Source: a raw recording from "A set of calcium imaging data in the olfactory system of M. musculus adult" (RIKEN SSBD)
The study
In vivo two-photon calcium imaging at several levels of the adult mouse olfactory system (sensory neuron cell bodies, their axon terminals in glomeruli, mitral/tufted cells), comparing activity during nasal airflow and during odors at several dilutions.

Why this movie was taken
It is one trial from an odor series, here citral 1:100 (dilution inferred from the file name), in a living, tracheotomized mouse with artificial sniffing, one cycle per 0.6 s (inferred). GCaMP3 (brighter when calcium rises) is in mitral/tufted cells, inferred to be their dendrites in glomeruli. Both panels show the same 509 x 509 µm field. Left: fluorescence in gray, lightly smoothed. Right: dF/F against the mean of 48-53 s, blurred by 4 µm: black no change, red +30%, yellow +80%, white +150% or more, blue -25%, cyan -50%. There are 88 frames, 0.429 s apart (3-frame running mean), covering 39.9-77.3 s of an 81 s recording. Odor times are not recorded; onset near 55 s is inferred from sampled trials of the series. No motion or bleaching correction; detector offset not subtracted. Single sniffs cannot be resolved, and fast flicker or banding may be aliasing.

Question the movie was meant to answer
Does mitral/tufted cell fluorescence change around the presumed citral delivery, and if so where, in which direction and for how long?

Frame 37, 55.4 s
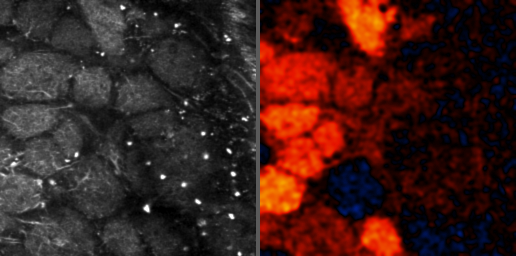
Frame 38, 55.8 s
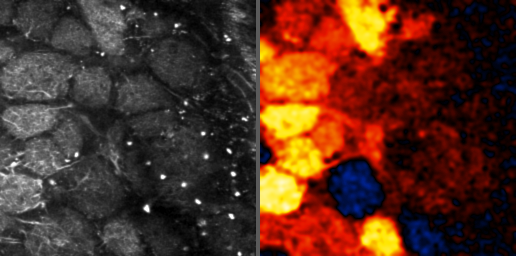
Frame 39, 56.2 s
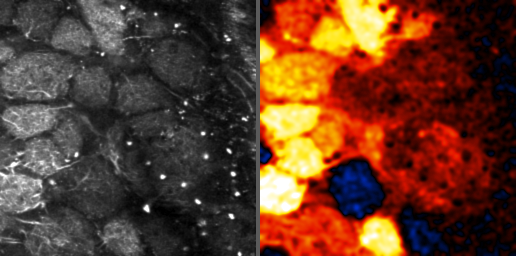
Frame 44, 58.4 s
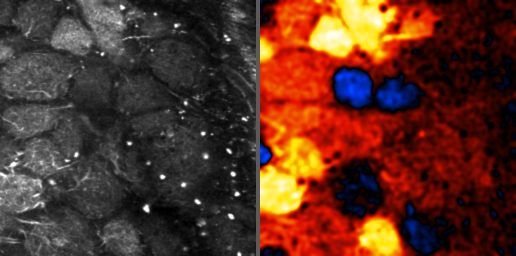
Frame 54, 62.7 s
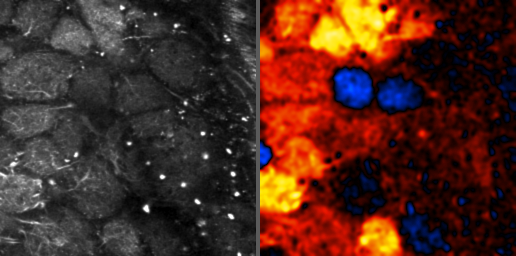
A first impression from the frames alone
Suppression follows a brief gain and outlasts the apparent odor offset with almost no recovery. Seen: the round tuft first rises (about +17% at 55.8 s), is below reference by 56.7 s, and holds near -20 to -25% to the end, about 10 s after most excited tufts fell at 67.4 s. Neither the decline of the excited neighbours nor their offset lifts it. Known: interneurons can inhibit both sensory terminals and tufts, and reduced glutamate input often accompanies mitral/tufted suppression. Inference: the suppression seems decoupled from total excitation. Candidates are long-lasting presynaptic inhibition, after-hyperpolarization of receptor-matched sensory neurons (brief activation, then block or inverse agonism by citral), or inhibition sustained by the few still-active glomeruli. The slight deepening at offset may only be the loss of positive out-of-focus haze from neighbours, which would also mean the true suppression during odor is understated.

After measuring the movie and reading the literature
Odor briefly excites, then lastingly dims, one glomerulus
In the smell-processing region of a living mouse, one round cluster of nerve-cell branches brightened for about a second when citral apparently arrived, then fell well below its resting brightness and stayed dim for at least nine seconds after most neighbours had switched off, in 3 of 3 recordings examined.

The cause cannot be tested here: no sensory-terminal signal, blocker, odor trace or odor-free movie exists in these files. What can be tested holds. In the round glomerulus, mitral/tufted fluorescence rises about 25% at apparent citral onset, is below baseline by 56.7 s, and sits near -29% during odor and -33% to the end, with about 3% of the drop regained. It does this in 3 of 3 movies. The glomerulus beside it does so in 2 of 3; in Citral_7 it is excited by up to 199% and ends only 6% below baseline.

It is not drift: a simulated 3-pixel shift changes the signal by at most 6%, while the measured shift is a third of a pixel and the dark patch follows the glomerular outline. Running-mean averaging and excerpting cannot create the plateau, though the excerpt hides its end. The first reader's haze idea is plausible: with a 0.7 haze weight, suppression is equal during and after odor in main, but that equality depends on the weight; the persistence does not.

The tuft also stops fluctuating (late/pre 0.22 to 0.36). This is weaker evidence than it looks, because a glomerulus that recovers after strong excitation shows 0.39 to 0.50.

The field offers a contrast, found after the fact. On raw signals from 20 ROIs, five of five glomerulus-movies that rose and then dipped during odor stayed low, whereas eight of eight that dipped without rising recovered. After haze subtraction this is six of eight, and ten of eleven. Most excited glomeruli never dip, and in Citral_7 two other ROIs end low without dipping during odor.

Failure of sensory input after strong activation is my preferred cause, at about 40%. The nearest opened paper, PMC8059884, found that mitral/tufted calcium suppression nearly always accompanies reduced glutamate, and PMC4585128 attributed minutes-long habituation to sensory neurons. But decoupling from total excitation is only partly supported. The round tuft ignores the collapse of its neighbours, yet two glomeruli remain roughly 75-100% above baseline after offset, and the left-middle one shows roughly four times its earlier sniff-frequency aliasing. Residual citral, or inhibition from those glomeruli, could hold the tuft down.

The source paper could not be read; the file name implies a supplementary figure. Suppressed and biphasic responses are well known. What is left is a repeatable persistence of about 9-10 s in one glomerulus of one animal, sometimes shared by its neighbour: a modest new case of a known phenomenon. Two relevant papers could not be opened.

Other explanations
1. Inhibition held by residual odor or still-active glomeruli, about 30%. For: after offset the left-middle glomerulus ends at +86 to +96% and the top triangular at +77 to +99%, and the left-middle one's component at the aliased sniff frequency is 7.3-8.5% versus 1.6-2.3% before; in main the beside glomerulus bumps up near the left-middle trough. Against: no such bump in the round one; only weakly seen in Citral_8.

2. Receptor-level block or inverse agonism by citral lingering in the mucus, about 18%. For: rise then fall as concentration builds; offset rebounds elsewhere. Against: no second rise in the round glomerulus up to 77 s (it could come later).

3. Long after-hyperpolarization or intrinsic inhibition of mitral/tufted cells, about 9%. For: excitation first. Against: far more strongly excited tufts end only about 4-13% below baseline, and suppression starts during odor.

4. Focus shift, drift, bleaching, haze or processing, about 2%. Against: sharp outline, 3 of 3 movies, neighbours unaffected, simulated shifts too small. The texture change is the one point in its favour.

5. End of artificial airflow, about 1%. Against: other glomeruli keep the 0.66 Hz aliased sniff rhythm after offset, and the drop begins at 56.7 s.

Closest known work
Nearest, opened: PMC8059884 (Moran et al., eNeuro 2021; passages read). Same: excited-then-suppressed and purely suppressed glomerular signals; mitral/tufted calcium suppression nearly always accompanied by reduced glutamate. Differs: 2-4 s odors, suppression scored only to 0.5 s after offset. Left as new: in one glomerulus the suppression lasts to the end of recording, about 9-10 s after apparent offset, in 3 of 3 trials.
- PMC4585128 (passages read). Same: prolonged odor weakens glomerular responses for minutes, attributed to sensory neurons. Differs: measures later test responses, not a fall below rest.
- PMC11908152 (passages read; no match on persistence). Same: mitral/tufted glomerular suppression growing with excitation. Differs: concentration functions.
- PMC6597857 (passages read). Same: artificial inhalation; detection of suppression depends on baseline activity. Differs: single inhalations.
- PMC13116878 (passages read). Same: glomerulus-specific, partly airflow-driven basal activity. Differs: 30-minute odor changes it little.
- PMC7335155 (passages read). Same: mentions inhibitory odor responses in sensory neuron glomeruli. Differs: mixtures.
- PMC5719977 and PMC5890244 (passages read): odor history and inhibitory mitral/tufted responses; not this persistence.
- Not opened: Economo 2016 (not in collection) and Patterson 2013 on odor afterimages (not found). Either may already cover it.

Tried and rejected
- Drift or focus step: lateral part rejected; local axial change unlikely.
- Real deepening at offset: not needed once haze is subtracted, but this depends on the chosen weight.
- Initial rise as haze only: rejected; it survives every weight tested in the round glomerulus.
- Airflow ending: rejected.
- Fluctuation loss as shot noise: rejected. Fluctuation loss as a signature specific to lasting suppression: also rejected, because the recovering lower-left glomerulus shows it.
- 'Excited first means lasting': rejected as a general rule; most excited ROIs recover.
- Processing: 3-frame averaging blurs onset by about one frame and cannot make a 20 s plateau; the 48-53 s reference was checked against the flat 40-55 s window; the excerpt ends at 77.3 s of 81 s, so recovery time is unknown. The dF/F coloring was not used for numbers.
- Large right-hand ROI falls after odor in Citral_7 (0.108 to 0.082) and starts low in 8 and 9: left open; trial order is unknown and drift is possible.

